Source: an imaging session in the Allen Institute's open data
# After a reward, a group of motor cortex cells answers the next start signal

A mouse spent 19 minutes earning water with the activity of a single neuron in its motor cortex. Judged by the score, it learned nothing. It succeeded on 15 of the first 41 trials and on 14 of the last 41.

Yet the circuit behaved in two very different ways, depending on what had just happened. When the previous trial had been rewarded, the controlling neuron and a group of partner cells often fired within a few seconds of the next start signal. When the previous trial had failed, the start signal left them nearly unmoved, and any success tended to come in the last few seconds. A normally busy neuron showed the mirror image, staying quiet for about 15 seconds after a reward. The difference was large, but it lasted about one trial and did not accumulate. Its cause could be the water itself or something that came with it.

## The circuit and the task

The cells lay 125 µm deep in primary motor cortex, in upper layer 2/3, in a one-year-old female mouse. Excitatory neurons in this layer combine input from sensory cortex and thalamus, and pass the result to each other and to the deeper neurons that command movement. Here they made the calcium indicator GCaMP6s, which brightens when a cell fires. Activity is given as percent brightening over baseline (ΔF/F).

A two-photon microscope followed 24 hand-picked cells about 19 times a second, during the task and during 3.6 minutes of rest beforehand. Four of them were nearly silent. Their signal stands in for the background glow of surrounding axons and dendrites, which has been removed from the activity reported for the others.

One cell, the conditioned neuron, was linked to a motorised water spout. Once this neuron was quiet, a trial began with the spout withdrawing and a tone sounding. Whenever the neuron's brightness passed a threshold, the spout stepped closer. Covering 6 mm, about 11 steps, within 10 seconds made a hit, and a lick then released water. Otherwise the trial was a miss. Daie and colleagues (bioRxiv, 2026) report that mice in this task typically improve within tens of trials, and that the conditioned neuron changes more than its neighbours.

This mouse licked promptly when the spout arrived, but its training history is not recorded. Between the rest period and the task it earned a handful of warm-up rewards, apparently with a different cell in control. That cell proved to be the conditioned neuron's strongest partner.

The rig also issued a blue-light command for a few seconds at the end of every trial, hit or miss. Its one clear mark was a dimming of about 3% across the cells, too abrupt to be neural. The records call it photostimulation and list two earlier brain injections of unnamed material, so an effect on activity or learning cannot be excluded.

## The conditioned neuron fires with a group, as the mouse moves

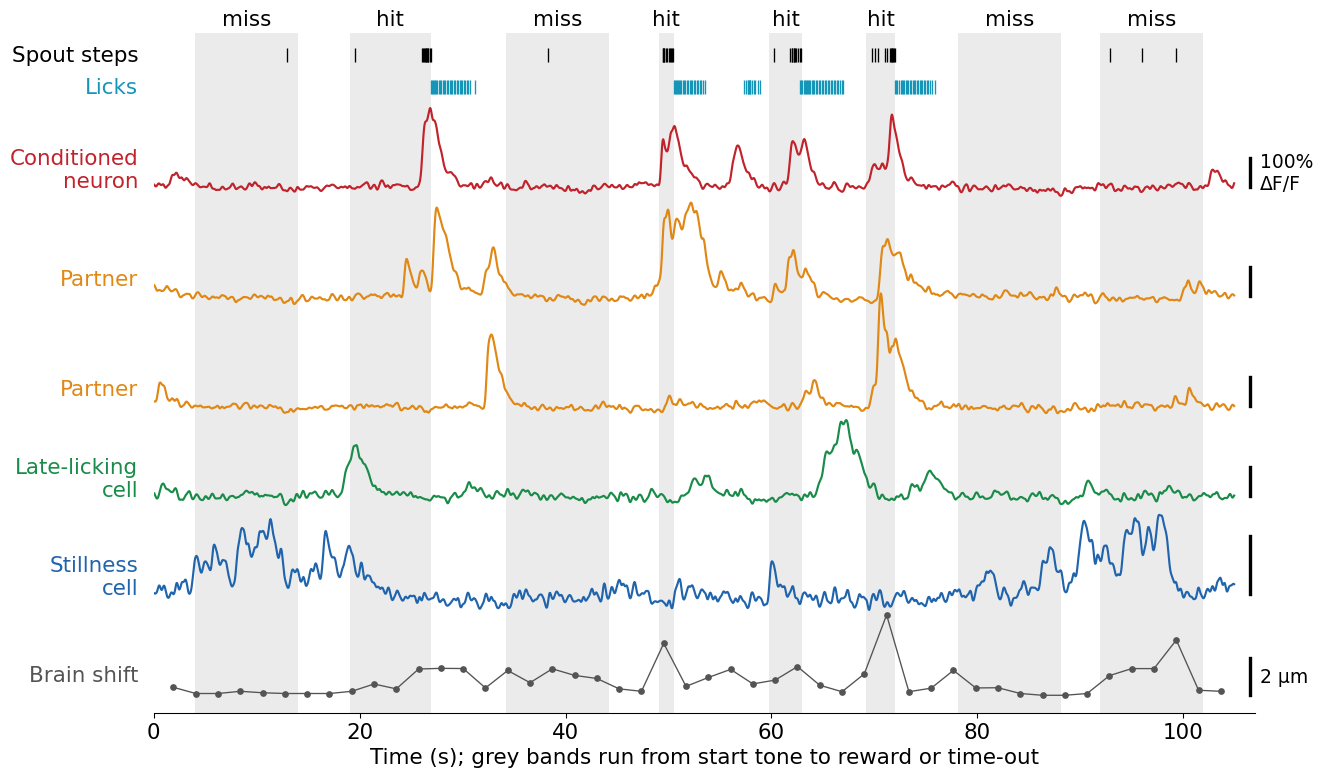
The figure shows eight consecutive trials. The conditioned neuron was quiet most of the time and then fired in bursts of a second or two. It produced 49 bursts above 50% ΔF/F during the task, with a median peak of 105%. The burst that completed a hit began a median of 1.3 seconds before the water. In 47 of the 53 misses there was no burst at all, and small fluctuations nudged the spout only about three steps. Success therefore depended mainly on whether a burst came.

The neuron seldom fired alone. Nine of the other 23 cells, here called partners, brightened with its bursts. Two did so strongly, by 78% and 55% on average, six by 12–22%, and one only marginally. The weaker ones are less certain, because a stricter allowance for background leaves six clear partners. They were not simply responding to water. They rose as much in the 15 bursts with no lick at the spout nearby (28%) as in the rest (29%).

The coupling was loose. The other cells together predicted 26% of the conditioned neuron's variance in held-out stretches of the recording, and it joined only 32 of the partners' 55 large events.

The body probably moved during these events. The brain shifted sideways by more than 1 µm in 56% of measurements taken during bursts, against 7% away from bursts and licking. Such shifts were much commoner just before reward (72%) than during the steady licking that followed (18%). They are unlikely to have created the bursts optically. The bursts decayed like calcium signals, the silent cells brightened by only about 9%, and half of the large shifts left the conditioned neuron at baseline. The likeliest reading is that the mouse made an effort, perhaps with its limbs or posture, and that the conditioned neuron belonged to the population engaged by that effort.

## The group responds to a new trial mainly after a reward

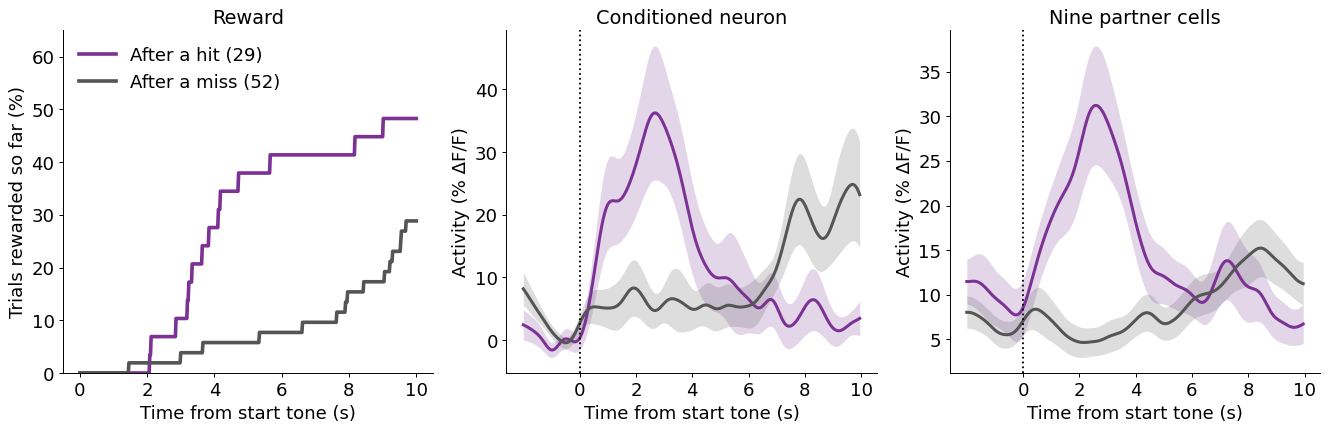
The curves split trials by the outcome of the one before; shading is the standard error. After a hit, 11 of 29 trials were rewarded within five seconds. After a miss, only 3 of 52 were (p = 0.0005). Successful trials took a median of 3.7 seconds after a hit and 8.0 seconds after a miss. The previous outcome predicted timing more clearly than eventual success, which was 48% against 29% (p = 0.10).

The conditioned neuron began a burst within about three seconds of the tone on 45% of trials after a hit and 8% after a miss. That much is expected, since its bursts make the hits. The partners, however, had no control over the spout during the task and showed the same pattern, with or without the cell from the warm-up. Over the first four seconds they rose by 13% after a hit and by nothing after a miss (p = 0.0002). The body seems to have moved too: the brain was shifted in 38% of measurements in that period after a hit, and in 9% after a miss.

This was not leftover calcium from the rewarded burst. About seven seconds separated the reward from the next tone, and the partners rose afresh from similar starting levels. The difference appeared in both halves of the session. It remained among trials that themselves ended in a miss (p = 0.004), so it did not depend on the spout arriving again.

Recent activity alone was not enough either. On 15 trials the partners had just been strongly active without a reward, and they did not rise at the next tone. The effect was also brief. A hit two trials back left no detectable trace once a miss had intervened.

After a miss, the conditioned neuron tended to fire late instead. Its mean activity went from 6% in the first four seconds to 17% in the last four (p = 0.03), as though the mouse eventually made an attempt of its own accord.

A plausible mechanism is that reward raises arousal or motivation for some seconds, and that the start signal launches the action mainly in that state. There are two rivals. After a hit the spout withdraws from the mouth over its full travel, which is a stronger sensory event than the short withdrawal after a miss. Longer withdrawals after near misses did not recruit the partners, which weakens this explanation without excluding it. Also, the gap between reward and tone varied little, so the mouse might simply have tried again a fixed time after drinking.

## Bursts arrive with little warning

The recorded cells showed no long build-up before a burst. The partners as a group were not reliably raised in the preceding second (p = 0.12), although three of them showed small early increases. On average, partners and conditioned neuron reached half of their peak within a tenth of a second of each other.

The earliest sign was in the background. It began to rise about 0.4 seconds before the conditioned neuron and reached half of its peak roughly 0.2 seconds earlier. Whether the body moved before or after the cells fired is unknown, because each measurement of brain position appears to average the preceding second or two.

This order would fit a shared input arriving in the surrounding axons and then recruiting the cell bodies together. That is a guess. Calcium signals in fine processes can rise faster than those in cell bodies, and 24 cells could easily miss a preparatory population.

## Three cells fall silent, and one stays quiet into the next trial

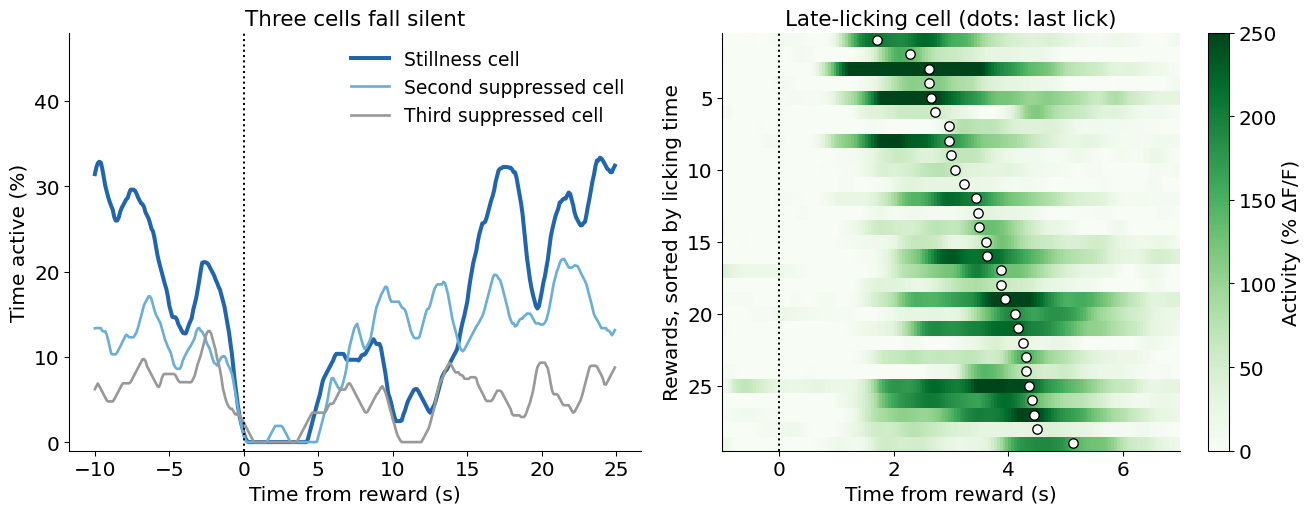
The left panel shows the opposite side of the circuit. Three cells were active, meaning more than 25% above baseline, for 29%, 14% and 7% of the session. In the five seconds after a reward those fractions fell to about 1% or less, lower than for any of 1,000 time-shifted comparisons. The silence held with or without allowance for background, and it continued after the brain had stopped shifting. The first and third cells were also nearly silent after bursts with no licking at the spout, so the effort itself seems sufficient to switch those two off.

The busiest of the three is called the stillness cell here. It fired in long, ragged episodes and was active 32% of the time when the brain was steady, against 12% when it was displaced. It had the same preference during the rest period, before any water was at stake.

Its recovery was slow. The second suppressed cell was back to normal about seven seconds after reward. The stillness cell took a median of 16 seconds to become active again, compared with about 9 seconds after an unrewarded burst and 7 seconds from a random quiet moment. Even when the following trial was a miss, it took 14 seconds. Just before a tone it was therefore active 11% of the time after a hit and 37% after a miss. It carried a trace of the last trial across the gap to the next.

It is tempting to cast this cell as the gate on the next attempt. Before the tone it was active 4% of the time ahead of hits won within five seconds, and 33% ahead of other trials (p = 0.007). But most quick hits followed a reward, and among trials with the same history the link was not reliable (p = 0.12). Nor did its activity differ ahead of hits and misses overall (p = 0.96). It reflects the animal's recent history, and may do no more than that.

Suppression during movement is well known in motor cortex. In the whisker region, about half of layer 2/3 units reduce their firing as whisking begins (Sreenivasan and colleagues, Neuron, 2016). In deeper output neurons, movement silences some cells by damping their voltage fluctuations, while noradrenaline helps drive others (Schiemann and colleagues, Cell Reports, 2015). Local inhibition could explain the quick silencing here. The long tail could come from slowly fading arousal, prolonged by renewed effort in the next trial. Neither inhibition nor arousal was measured.

## One cell fires as drinking winds down

The right panel shows a neuron with a separate role. It took no part in the bursts and was silent in the first second after reward, when licking was fastest. It then responded after 26 of the 29 rewards, with a median peak of about 150%. Events above 60% ΔF/F, the mark of a response here, occurred in only 30% of randomly placed windows.

Its timing followed the mouse's behaviour. Licking bouts lasted from 1.7 to 5.1 seconds, and the cell peaked later when the bout was longer (rank correlation 0.61, p = 0.001). It typically reached half of its peak 1.3 seconds before the last lick and peaked 0.2 seconds before it. Because the indicator peaks roughly when firing subsides, the cell seems to fire through the final, slowing licks. The blue-light command fell in the same period, but the same command after misses was accompanied by such an event only 9 times in 53.

The cell could be reporting swallowing, an emptying spout, or the decision to stop. Cerebellar Purkinje cells ramp before lick bouts end (Gaffield and colleagues, eLife, 2022), and the cerebellum reaches motor cortex through the thalamus, so that is one possible source. However, 19 of the cell's 50 events, generally smaller ones, came with no licking at the spout, so it is not purely a stop signal.

## The partnerships were there before the task

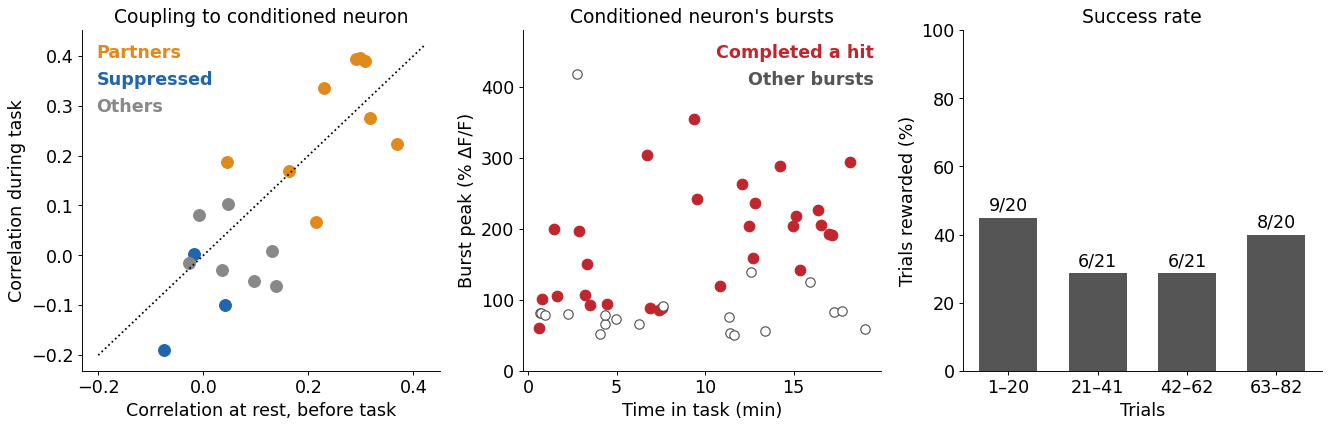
The left panel compares each cell's correlation with the conditioned neuron at rest and during the task. The two patterns matched closely (r = 0.79 across 19 cells). The three cells most tightly coupled to it in the task, at about 0.4, were already coupled at about 0.3 during rest.

The conditioned neuron also burst about as often at rest as in the task, 2.7 against 2.5 times a minute. The resting bursts were smaller, with a median peak of 67% against 105%, although only nine were seen. The partners' joint events were no smaller at rest, peaking at 70% against 57% in the task. The task thus appears to have used a group that was already active, in which the conditioned neuron now fired harder. Shared inputs or established local connections could both produce such a stable pattern, and correlations cannot tell them apart.

## Winning bursts grew, but did not become more frequent

The middle panel shows the one hint of lasting change. Bursts that completed a hit doubled in median size, from 105% in the first half of the session to 204% in the second (trend p = 0.006). The partners' peak at those moments barely changed, from 51% to 57%, and neither background nor brain movement showed a reliable trend. This resembles the selective growth of the conditioned neuron described by Daie and colleagues.

Several observations argue against calling it learning. Across all bursts, rewarded or not, the difference between halves was not reliable (p = 0.19). The neuron's mean activity stayed at about 10%, and it produced 26 bursts in the first half and 23 in the second. Its largest burst, about 420%, came in the third minute, between trials. Its baseline also dimmed by about 8%. The experimenter adjusted the threshold several times, but from start to end its effective level still rose from 39% to 47% above baseline. Later hits therefore needed somewhat larger bursts, and selection could account for part of the growth.

Whatever its cause, the growth brought no extra water, as the right panel shows. A modest burst was often enough to bring the spout in, and nearly nine in ten misses contained no burst to enlarge.

## What this session suggests

Controlling a device with one neuron involves at least two problems: making that neuron fire strongly when its group is active, and activating the group at the right time. In this one mouse, the first may have improved. The second depended heavily on how the last trial had ended, and runs of quick hits kept breaking down.

The observations are a quick response on the trial after a hit, a pre-existing group tied to movement, and a slowly recovering silence in an opposing cell. That a single arousal state links them is a hypothesis. It predicts that a free drop of water after a miss, given without moving the spout, would quiet the stillness cell and restore the early burst on the following trial.

